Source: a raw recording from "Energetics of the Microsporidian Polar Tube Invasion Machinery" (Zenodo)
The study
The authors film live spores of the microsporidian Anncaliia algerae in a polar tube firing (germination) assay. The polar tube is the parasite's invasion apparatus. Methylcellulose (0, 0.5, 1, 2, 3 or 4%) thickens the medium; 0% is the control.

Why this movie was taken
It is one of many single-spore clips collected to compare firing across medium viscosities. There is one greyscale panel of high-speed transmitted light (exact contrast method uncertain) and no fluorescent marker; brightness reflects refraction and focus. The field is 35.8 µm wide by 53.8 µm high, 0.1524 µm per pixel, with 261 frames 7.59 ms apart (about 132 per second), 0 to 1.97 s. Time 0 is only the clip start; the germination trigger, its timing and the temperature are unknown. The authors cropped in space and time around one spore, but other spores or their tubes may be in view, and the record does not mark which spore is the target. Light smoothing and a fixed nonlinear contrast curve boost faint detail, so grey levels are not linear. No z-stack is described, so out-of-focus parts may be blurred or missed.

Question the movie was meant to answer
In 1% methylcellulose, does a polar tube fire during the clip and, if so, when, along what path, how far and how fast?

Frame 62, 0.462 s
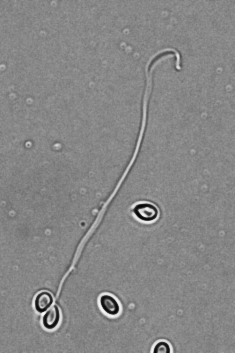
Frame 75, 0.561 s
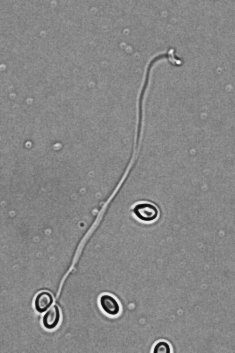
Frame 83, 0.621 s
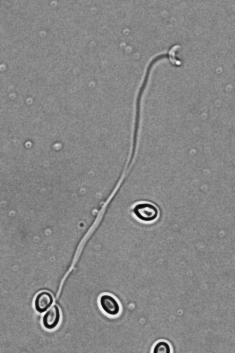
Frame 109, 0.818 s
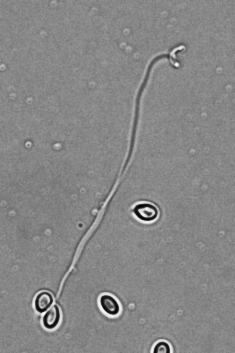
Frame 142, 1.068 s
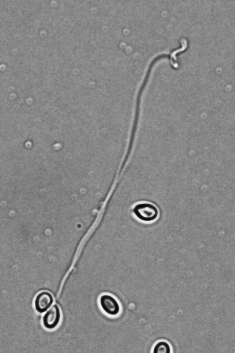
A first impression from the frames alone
Eversion has two regimes: a fast shot, a near-stall, then about 0.9 s of creep through fixed bends. Seen: about 47 µm of tube is out by 0.462 s. In-plane gain is then unclear until about 0.56 s, after which the free arm lengthens at about 16 µm/s and then only 3–5 µm/s until about 1.485 s. Each new stretch extends beyond a bend that stays put. Established: the tube everts at its tip, and A. algerae firing is reported to last about 1.6 s. Inference: most of that duration may be a slow tail adding only a few µm. A roughly constant pace fits steady resistance (inner-tube friction, viscous cargo) under weak residual pressure better than elastic recoil, which should fade. Creep in the same medium that allowed a shot about a hundred times faster makes external methylcellulose drag an unlikely sole limit.

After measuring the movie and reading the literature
Invasion tube still creeps in its "static" phase
After shooting out most of its invasion tube in about a third of a second, this parasite went on adding visible tube at the tip many times more slowly until its contents emerged; all four tubes that delivered contents in the opened movies showed such a slow stage, although one seemed to pause at its end.

The decisive test, tube length in three dimensions, cannot be run on these single-plane clips, so everything below is projected length.

Anncaliia algerae infects by turning a coiled tube inside out and passing its cell contents through it. Published accounts describe rapid elongation, a static phase of about 0.8 s, then cargo emergence. This clip shows visible tube still being added late in that sequence.

The shot is ordinary: exit at about 0.10 s, peak roughly 260-390 µm/s, 46.5 µm by 0.46 s, about 88% of the final 53 µm. The hook then swings through the optical axis, so the apparent stall at 0.46-0.56 s, and the 16 µm/s just after it, are not reliable rates.

From about 0.85 to 1.43 s a kymograph gives 3-5 µm/s. The bend stays in place and a second bend forms at the advancing tip, which simple rotation does not predict. Drift is negligible and no frames repeat. Against a perfectly rigid arm, width at one position grew for about 16 frames after the tip passed, and another position drifted sideways by 0.17 µm, so a small tilt or focus contribution remains.

The tip then quickens to about 8.5 µm/s before cargo appears at 1.55 s. A nominal 29 µm/s in the last four frames is weak, because temporal smoothing and emerging cargo can both inflate it.

I followed 8 tubes in 6 movies. Four delivered cargo, and all four crept first: three measured, one judged by eye. Three of the four quickened before delivery; the fourth showed no growth for about ten frames first, which speaks against a general surge. Two of the four tubes without visible cargo ended static, one advanced slowly until leaving the crop, and one could not be measured. Rates in other tubes are hand-traced, uneven and partly out of focus.

External drag is an unlikely limit: speed differs by roughly two orders of magnitude within one medium, one 0% tube also creeps, and the paper finds no viscosity effect on length or peak speed. That is not a test across viscosities. Internal resistance under weak residual pressure is plausible but untested, and the argument against elastic recoil is not demonstrated. A shared push with the abrupt nuclear expulsion described in the paper is only a hypothesis.

The nearest opened paper, PMC7526891, calls this interval static; what is left as new is tip lengthening within it. The source paper's plots, fitted with one sigmoid, may already contain the tail, and Frixione 1992 was not reachable.

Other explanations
1) Projection: the arm rotates or comes into focus from depth. Fits the stall and the early 16 µm/s and was not ruled out by any 3D measurement later. Against it after frame 112: stationary bend, second bend forming at the tip. For it: width growth at s=3.05 µm and slow centre drift. About 15% as the main cause of the creep.
2) External drag of methylcellulose. Against: roughly 60-130 times faster earlier in the same medium; tail in one 0% tube; paper reports no viscosity effect on length or peak speed. Not tested across viscosities here. About 5%.
3) Stretching or straightening of the whole tube. Against: the bend near the tip does not advance; straightening is mainly at cargo exit. About 5%.
4) Lumen or membrane extruding from a finished tube. The segment looks and bends like tube, but without a wall label it is not excluded. About 15%.
5) Final rise produced by emerging cargo or by smoothing. Serious for the last 1-2 frames of the main movie and the last point of the 1% tube; does not explain frames 191-200. About 40% for the fastest values.
6) Tip catching on glass: not tested; arms at different focus also creep.

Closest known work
NEAREST, opened in passages: PMC7526891 (Jaroenlak 2020), same species: T_EXT90 830±170 ms, total about 1.6 s, Vmax 235±61 µm/s, hooked end, then a phase 2 'static at its maximum length' for 790±360 ms (n=20), then cargo. Same: shot, hook, an interval of similar length before cargo. Left as new: visible tip lengthening inside that interval (4 of 4 delivering tubes here) and, less surely, a rise before cargo (3 of 4). Caution: their T90 to maximum span and their definition of phase 2 may place part of this creep in their elongation phase.
PMC10942582 (passages opened): same dataset, static phase named, two-stage nuclear movement, single-sigmoid fit.
PMC10931468 (V. necatrix; passages opened): maximum length in under 1 s; no creep found in passages read.
PMC10381864 (review; passages opened): repeats that length does not change in phase 2.
Frixione et al. 1992, discharge dynamics: not reachable, seen only as a citation; could already contain a slow end phase and is the main threat to novelty.
PMC10865828, PMC10468886: search hits only, not opened.

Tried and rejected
True stall at frames 62-74: rejected, hook points along the optical axis. 16 µm/s as growth: not accepted. Kymograph values after frame 205: invalid (bead breaks the threshold) and dropped. Automatic kymograph of 0% Spore 8: stepped at a focus jump, with a flat stretch in 173-179. My first draft said profile width does not change, that the surge was several-fold, and that the creep was independent of viscosity; a check, a check and the count do not support those wordings and they are withdrawn. Sigmoid-plus-line break time: not interpretable. Drift and duplicates: none. Five literature searches gave no report of creep; older closed papers not reached.

